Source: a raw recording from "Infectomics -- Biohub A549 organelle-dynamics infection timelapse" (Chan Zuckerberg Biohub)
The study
The archive films live human A549 lung adenocarcinoma cells carrying fluorescent organelle reporters, uninfected or infected with Zika or Dengue virus, by label-free and light-sheet fluorescence microscopy, to follow organelles during infection. With this marker there are 8 uninfected and 8 Dengue fields.

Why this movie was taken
It is one Dengue field (MOI 5, well C2) of that collection, not chosen for any event. Top panel: fluorescence, green = TOMM20 (mitochondria), magenta = mCherry viral infection sensor. From general knowledge, not the record, such sensors are anchored in the endoplasmic reticulum and move into the nucleus once cut by the viral protease. Bottom panel: label-free phase of the same field, one plane. 125 frames, 10 min apart, from 4 h to 24.67 h after infection (taking the archive's 'hours post perturbation' as the first frame); 0.185 µm per pixel. Fluorescence is a projection that may not span the whole cell depth, at gamma 0.7 and fixed contrast; bright parts can saturate. Bleaching, drift and focus are uncorrected. Virus was added before filming.

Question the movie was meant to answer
Do the sensor's location and brightness, the mitochondria and the cells' shape, number or survival change over these hours, and if so when and in which cells?

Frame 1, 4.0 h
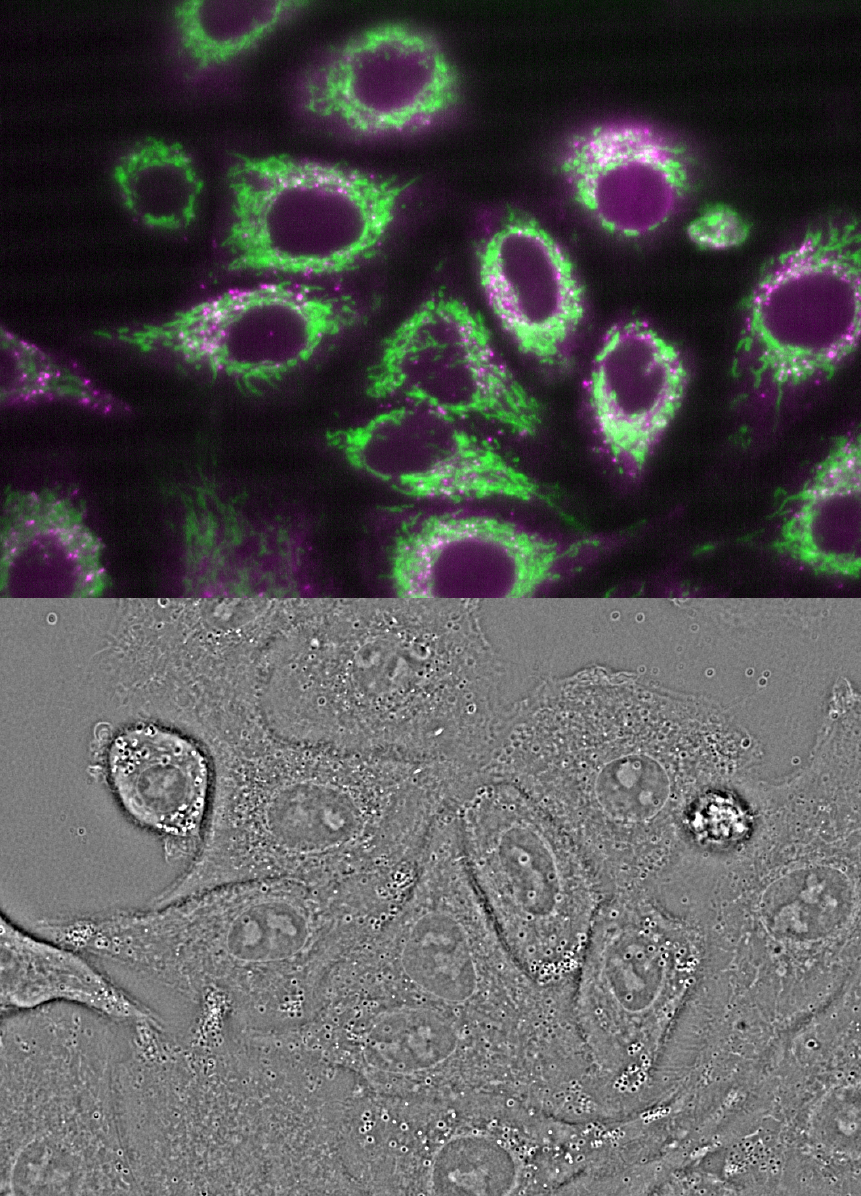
These are A549 lung epithelial cells 4 h after dengue was added. Dengue enters by endocytosis, and its RNA is translated at the endoplasmic reticulum (ER) into a polyprotein that the viral NS2B-3 protease helps cut. If the sensor works as such sensors usually do, that protease frees mCherry from the ER to enter the nucleus, so a rising nuclear signal would report viral translation in that cell. TOMM20, an outer-membrane import receptor, outlines the mitochondria, which supply ATP and also carry antiviral signalling and death decisions.

Most cells look healthy: they are flat and spread, with intact nuclei and clear nucleoli, and their mitochondria form dense, mostly tubular networks around the nucleus. The sensor sits in perinuclear puncta among the mitochondria, perhaps in lysosomes or ER-derived clusters, but a weak, diffuse nuclear signal is already present in nearly every cell. So early and so widespread, it is probably baseline leakage or out-of-focus light; only a further rise would argue for infection. One cell at upper right already has a brighter nucleus, from either higher expression or early cleavage.

Beside it lies a small, round, granular body with clumped TOMM20, probably a dying cell or its remnant. A compact, vacuolated cell at the left edge of the sheet also looks stressed or poorly spread. Neither can be blamed on virus from one frame.

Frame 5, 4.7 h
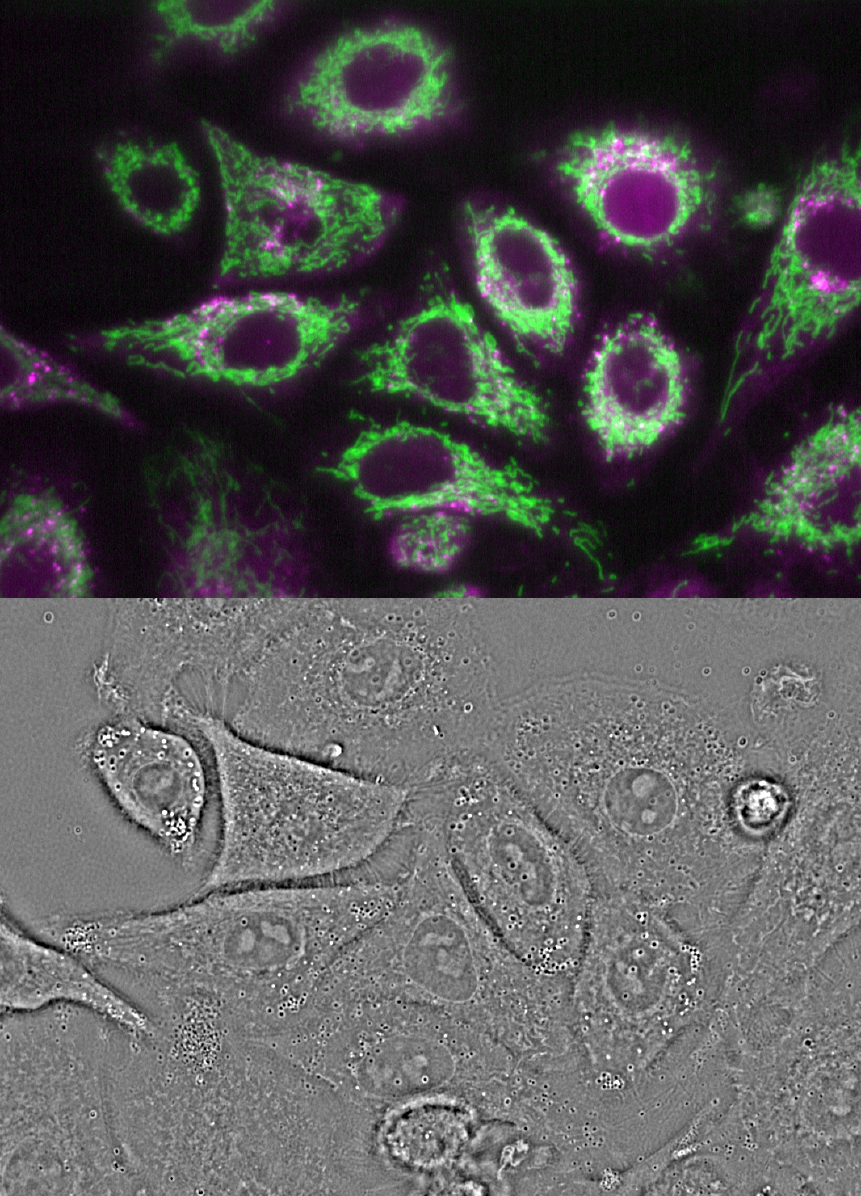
Two cells lose their flat shape and their nuclear boundary within about half an hour, most likely by entering mitosis rather than through viral damage. The bottom cell is flat at 4.2 h; by 4.3 h it has pulled in its margins and its mitochondria and sensor occupy the former nuclear area, and by 4.5 h it is round. By 4.7 h it is a smaller body beside irregular, bleb-like material, with more TOMM20 signal at the field edge. That could be a daughter pair splitting or a cell fragmenting in apoptosis, though the orderly rounding favours division.

The polygonal cell next to the compact left-hand cell follows at 4.7 h: it retracts, leaving fine retraction fibres, and its nucleus and nucleoli vanish from phase, as expected when the nuclear envelope breaks down.

The small granular body loses TOMM20 signal, supporting a dying remnant, though it may also be lifting out of focus. Nuclear sensor shows no clear rise anywhere, so there is no evidence yet of viral protease activity.

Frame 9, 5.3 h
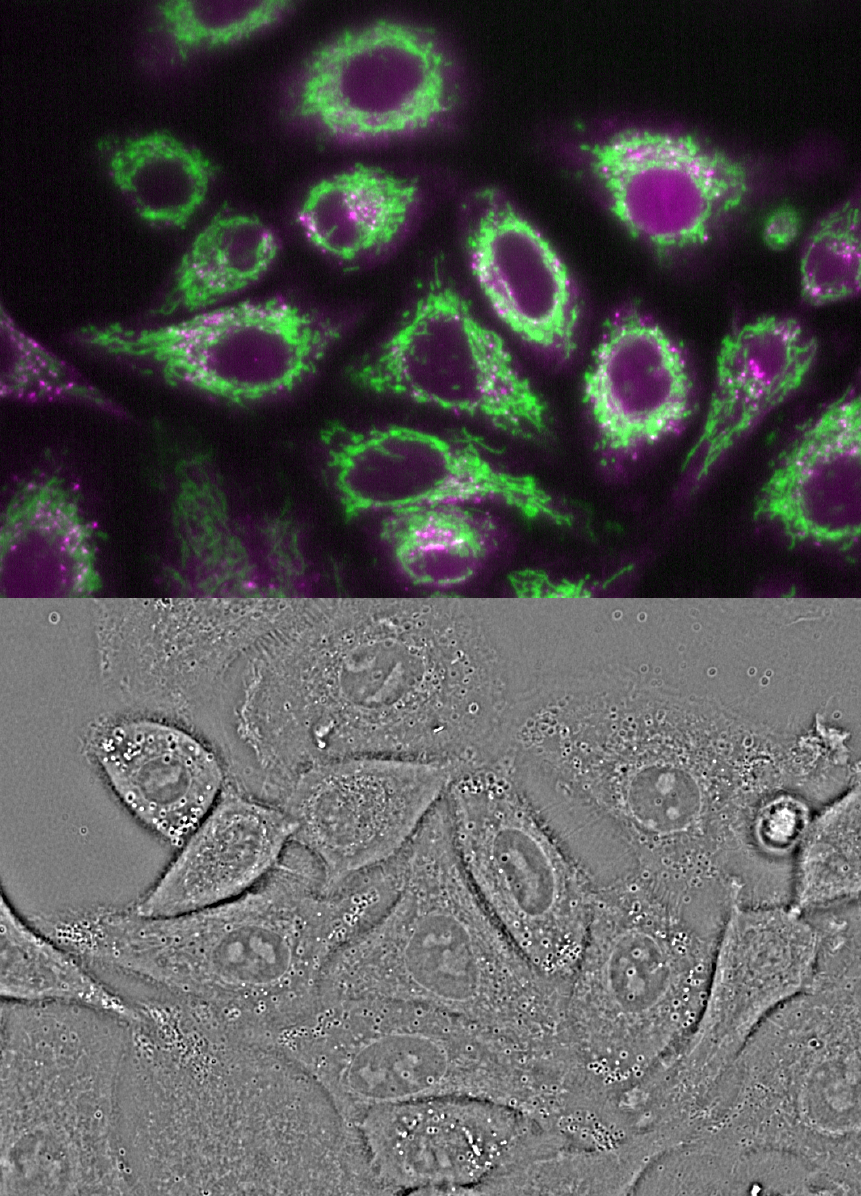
Two cells complete mitosis, so this early dengue exposure has not stopped division here. The polygonal cell rounds at 4.8 h, its cleavage furrow pinches it in two by 5.0 h, and both daughters are respreading by 5.2 h. The cell at the right edge loses its nuclear outline at 4.8 h, rounds, and by 5.2 h is two blebbing daughters that flatten by 5.3 h. Those blebs were transient, probably cortical contraction during cytokinesis. The bottom cell likewise respreads and survives, so its earlier blebs fit division better than apoptosis.

In the right-edge cell, the long tubular mitochondria shorten during rounding and are threadlike again in the daughters, consistent with the Drp1-driven fission known from other dividing cells, which helps share mitochondria. Both daughters inherit sensor puncta, but their re-forming nuclei look dimmer than the mother's, probably because nuclear mCherry dispersed at envelope breakdown and is not yet fully reimported.

The non-dividing upper-right cell gains clearly: its nuclear mCherry rises by about 40% between 4.7 and 5.3 h, while most other interphase nuclei barely change. That is a possible first sign of protease cleavage, though one cell over so short a time cannot prove it.

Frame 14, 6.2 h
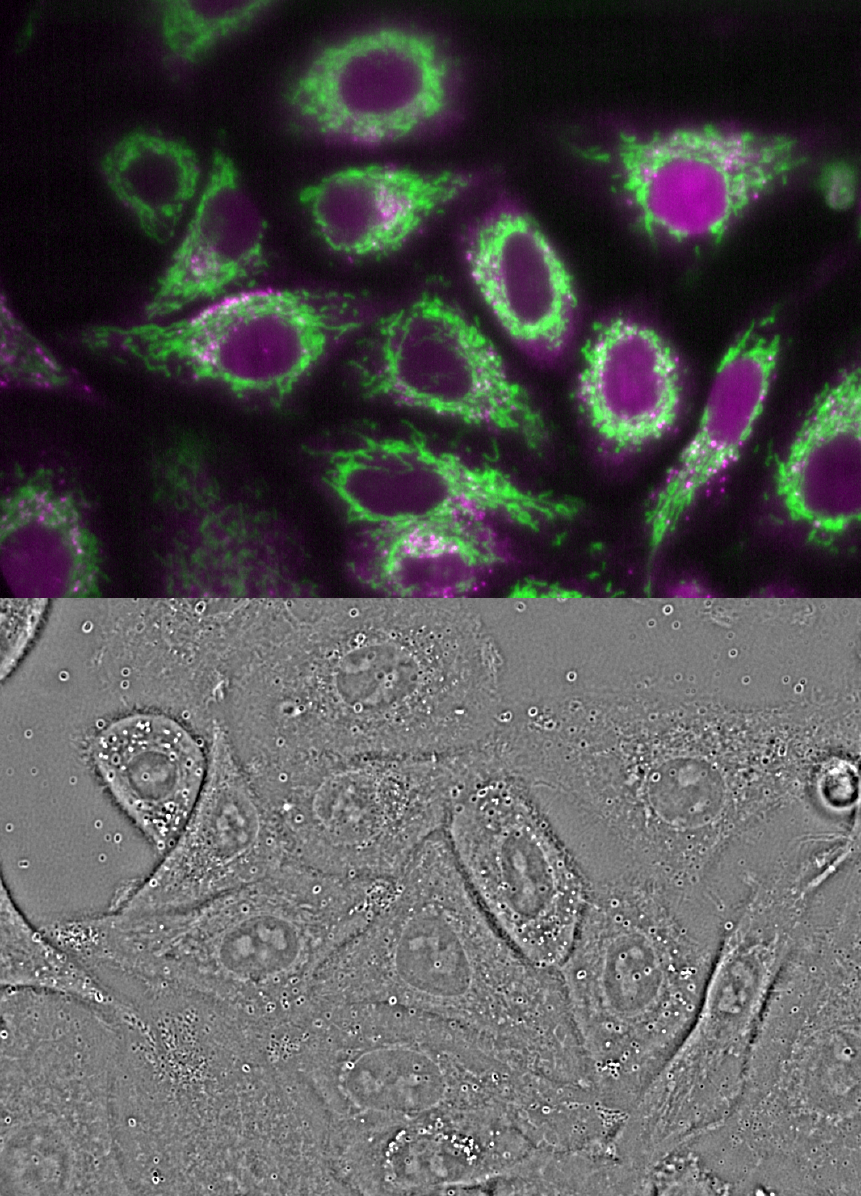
The newborn daughters are rebuilding interphase nuclei and returning mCherry to them, which supports the earlier reimport explanation. In the elongated right-hand daughter, the nucleus is dim and overlain by sensor puncta at 5.3 h, fills evenly by 5.8 h, then changes little. Its sister brightens too before leaving the field. Nucleoli become clear again in the elongated daughter and the left-hand pair, so ribosomal gene transcription has probably resumed. Because this refilling follows nuclear envelope re-formation, it cannot be read as dengue protease activity, although cleavage could add to it.

The daughters also respread: the elongated one draws its mitochondria into a long tail of parallel threads, probably along microtubules.

Two non-dividing cells move mCherry into the nucleus. In the upper-right cell the nucleus, at first about half as bright as its perinuclear sensor, overtakes it by about 5.5-6 h; the oval cell below follows, its nuclear signal rising by half to 6.0 h. Both keep nucleoli and tubular mitochondria. A nucleus gaining on its own cytoplasm suggests relocation after cleavage more than higher expression. The neighbouring remnant's TOMM20 stays blurred, and no new death is evident.

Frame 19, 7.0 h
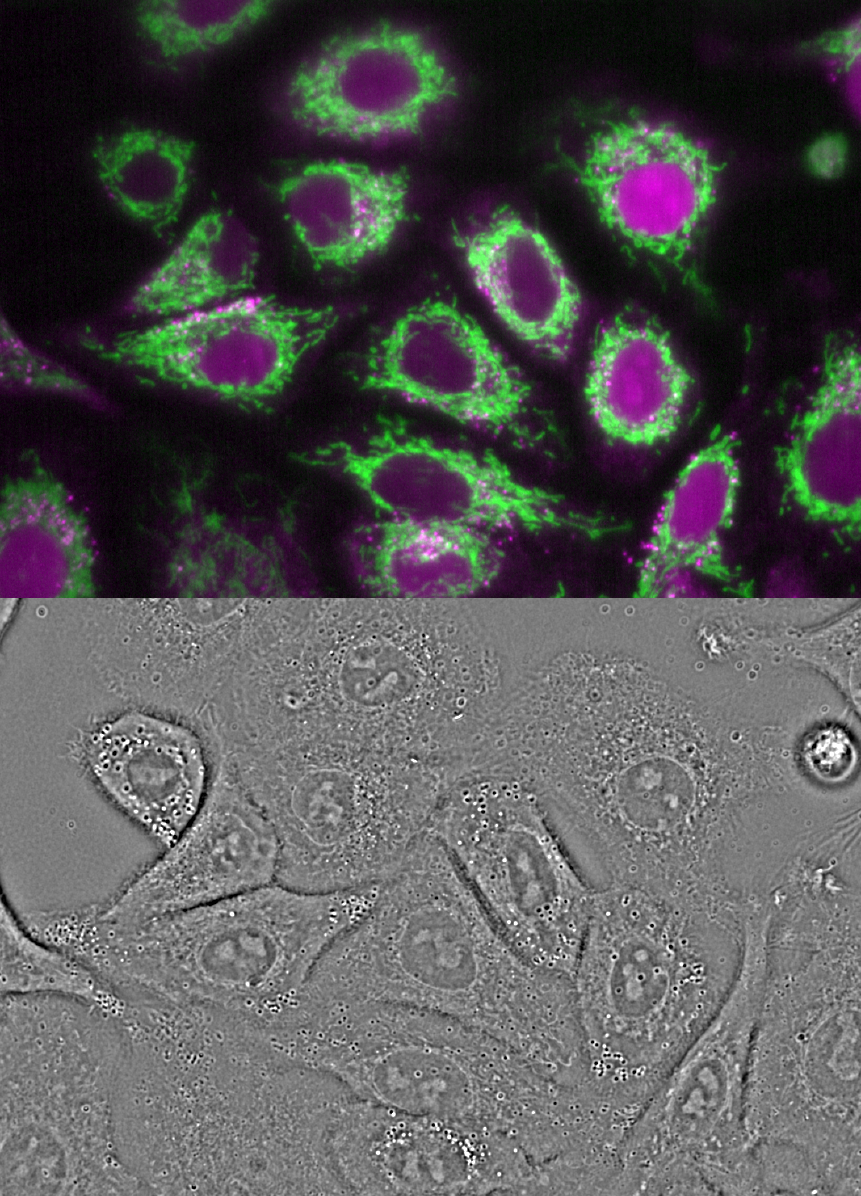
The sheet is remodelling through cell movement, with no new division or death, while more cells shift the sensor into their nuclei. The elongated daughter migrates away from its former upper end: its nucleus travels roughly 20 µm in 50 min, while a thin tail is left behind, almost emptied of mitochondria apart from a few stray threads. Its mitochondria are probably carried with the nucleus by the cytoskeleton, and the nucleus becomes broader as the cell body shortens.

The upper-right cell also changes shape, drawing its mitochondria out of two side extensions into a rounder perinuclear network while its margin stays spread as a broad lamella. This looks like repolarisation rather than rounding for mitosis or death, because its nucleus, nucleoli and tubular mitochondria remain intact.

Its nuclear mCherry is still rising and by 7.0 h is more than twice its perinuclear level, which has itself fallen; that points to relocation rather than extra synthesis. The oval cell below gains proportionally more, by over half since 6.0 h, and the spindle-shaped left-hand cell's nucleus now also outshines its cytoplasm. All three fit early protease cleavage. A cell entering at the upper-right edge already has a bright nucleus, but its earlier history is unknown.

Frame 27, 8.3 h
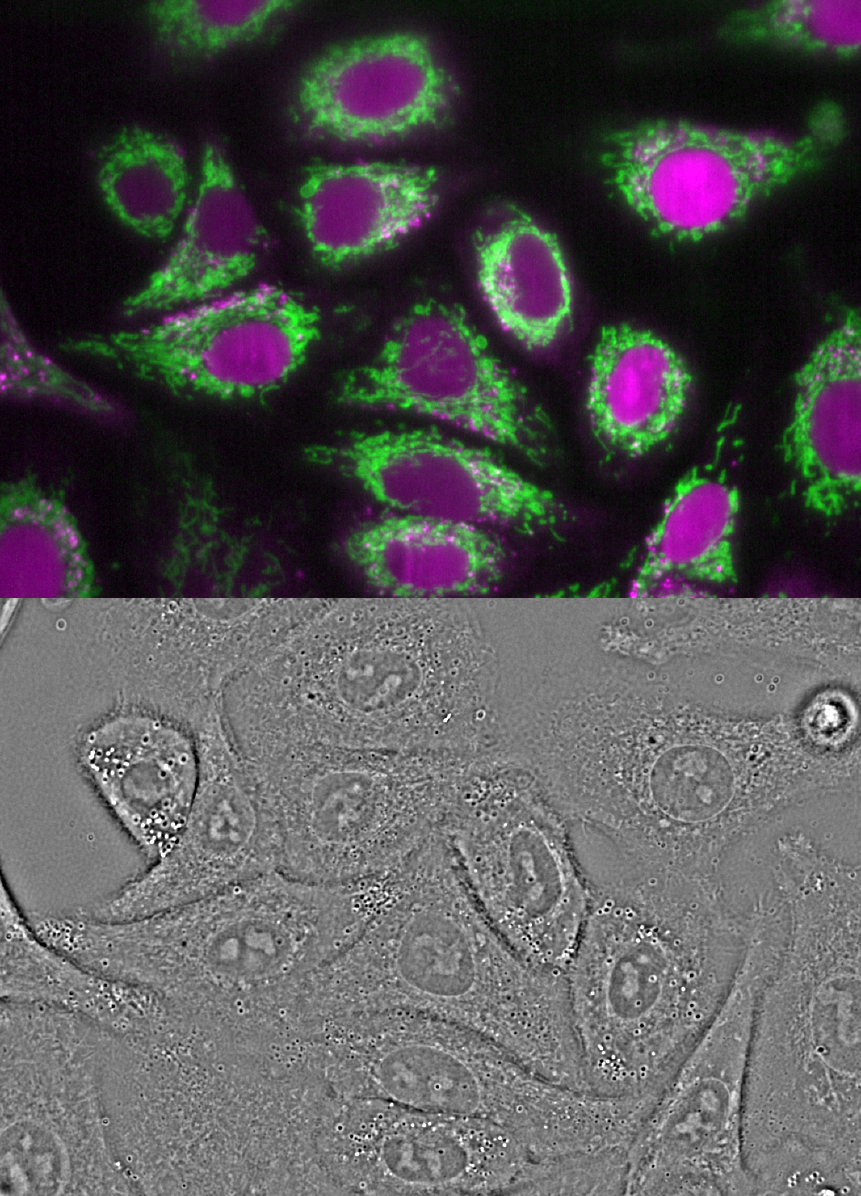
Nuclear mCherry is now rising across the sheet, most likely because dengue protease has begun cutting the sensor in many cells. At 7.0 h only a few nuclei outshone their own perinuclear sensor; by 8.3 h most do. In uninfected fields of the experiment nuclei stay at about half the perinuclear level, so leakage or steady reporter accumulation does not explain this. In other dengue-infected cells a similar ER-anchored reporter began moving to the nucleus about 8 h after infection, but not in mock cells [PMC9640912].

The upper-right and oval cells lead, with nuclei about three times their perinuclear level; the upper-right one is nearing saturation. Its nucleus stays large, with nucleoli and a sharp envelope, so compaction is not the cause. The oval cell's nucleus narrows, so squeezing the same mCherry into less area could account for part of its gain.

The upper-right cell also polarises: it withdraws its lower mitochondrial strands and sends tubules into a new extension reaching the round remnant, probably along microtubules. The contact may be chance; no engulfment is visible. One left-hand daughter stretches up beside the compact cell, carrying its nucleus along.

Mitochondria elsewhere remain largely tubular, and no cell divides or dies. The compact, vacuolated cell persists, so its appearance did not signal imminent death.

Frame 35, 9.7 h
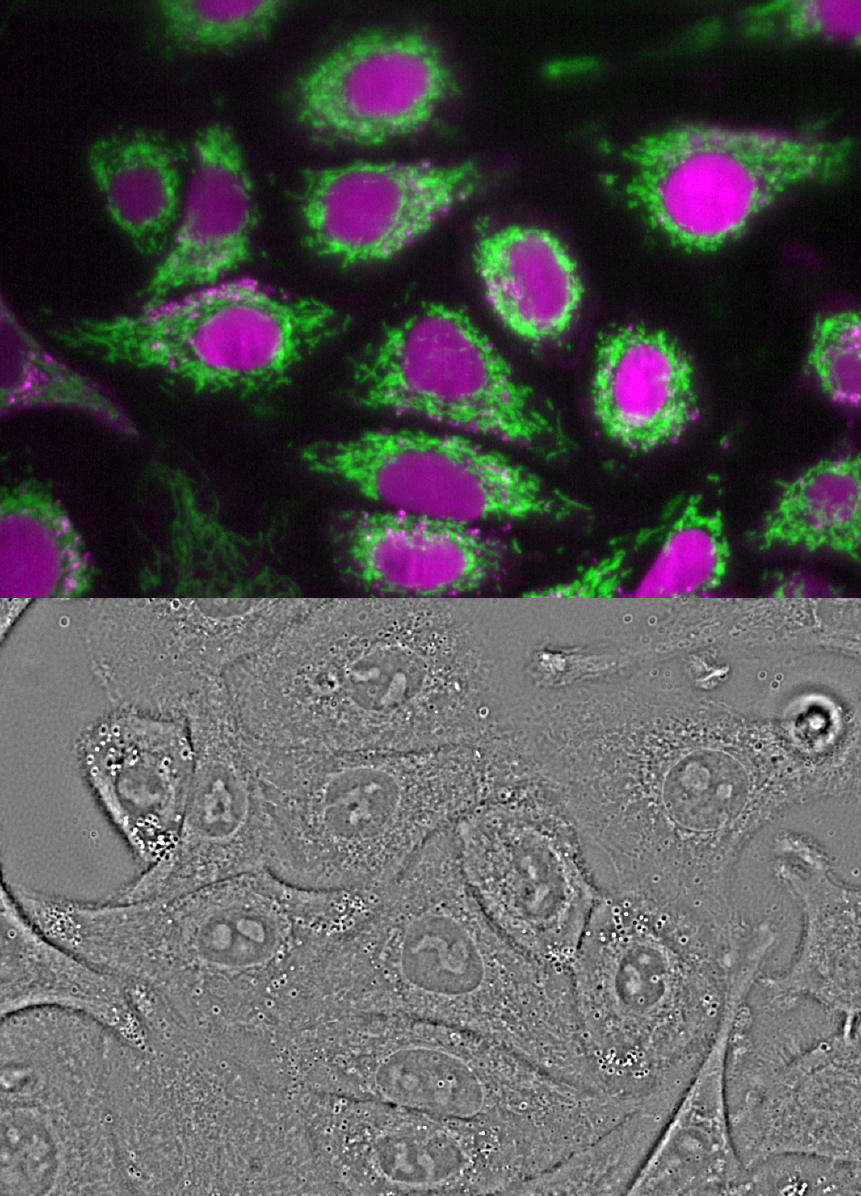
Dengue protease activity appears to be spreading through the sheet, since nuclear mCherry climbs steeply in nearly every interphase cell. Between 8.3 and 9.7 h the top, central, lower and left-hand nuclei gain about 50-80%, and nuclei now stand at roughly 1.6 to 3.5 times their own perinuclear signal. Nuclei in uninfected fields stay at about half, so widespread infection explains this better than leakage or reporter accumulation. The upper-right and oval nuclei are brightest and saturate, so further gain in them is hidden.

The large cell at the right edge divides all the same, so mitosis still runs to completion almost 10 h after virus exposure. It is flat with an intact nucleus at 9.0 h and round by 9.2 h, with short, scattered mitochondria and no distinct nuclear mCherry, as expected once the nuclear envelope opens. By 9.5 h it is two daughters, which are respreading at 9.7 h. The upper daughter shows a recognisable nuclear signal again, while the lower one's is dimmer and crossed by puncta, probably reflecting reimport in progress.

Mitochondria stay mostly tubular, and no new death appears.

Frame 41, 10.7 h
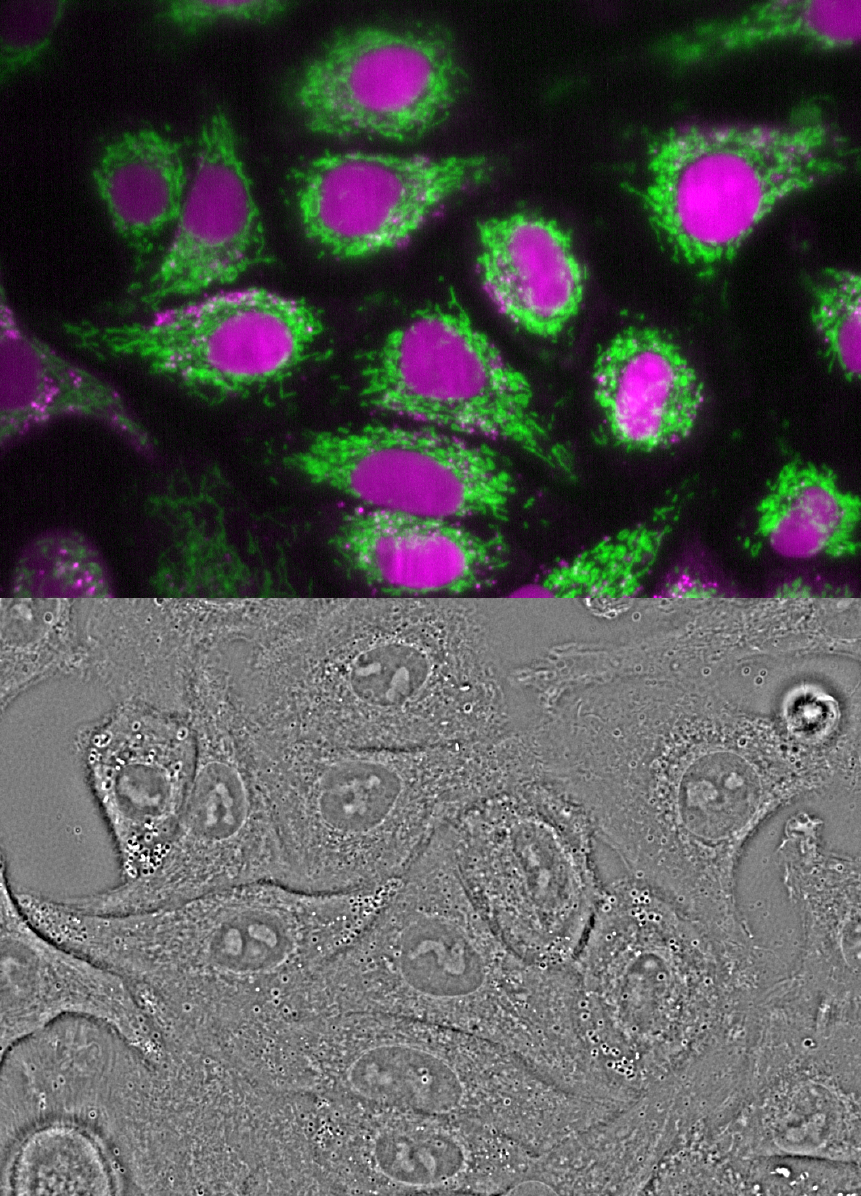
Another cell, at the lower left, enters mitosis, so virus exposure still has not blocked the cell cycle by 10.7 h. It stays flat with a mCherry-filled nucleus until about 10.3 h, then retracts and rounds by 10.5 h. By 10.7 h its nuclear mCherry has faded to a weak haze with scattered puncta, as expected when the nuclear envelope opens and the reporter disperses. Division itself is not yet visible, but smooth rounding without fragmentation favours mitosis over death.

The lower daughter from the previous division gathers its mitochondria into a dense perinuclear cluster, and its nucleus brightens. Reimport explains the first refilling, but cleaved sensor is probably adding to it, as in the non-dividing cells. The elongated daughter carries its nucleus out of the field, with its trailing mitochondrial threads withdrawing behind it.

Nuclear mCherry keeps rising in the rest of the sheet, by about a fifth to a third in the top, central and left-hand cells since 9.7 h. In the oval cell, the body spreads wider and mitochondria now overlap the nucleus, so its sensor is harder to judge; it and the upper-right nucleus are saturated, so a level signal there means little. Non-dividing cells keep largely tubular mitochondria.

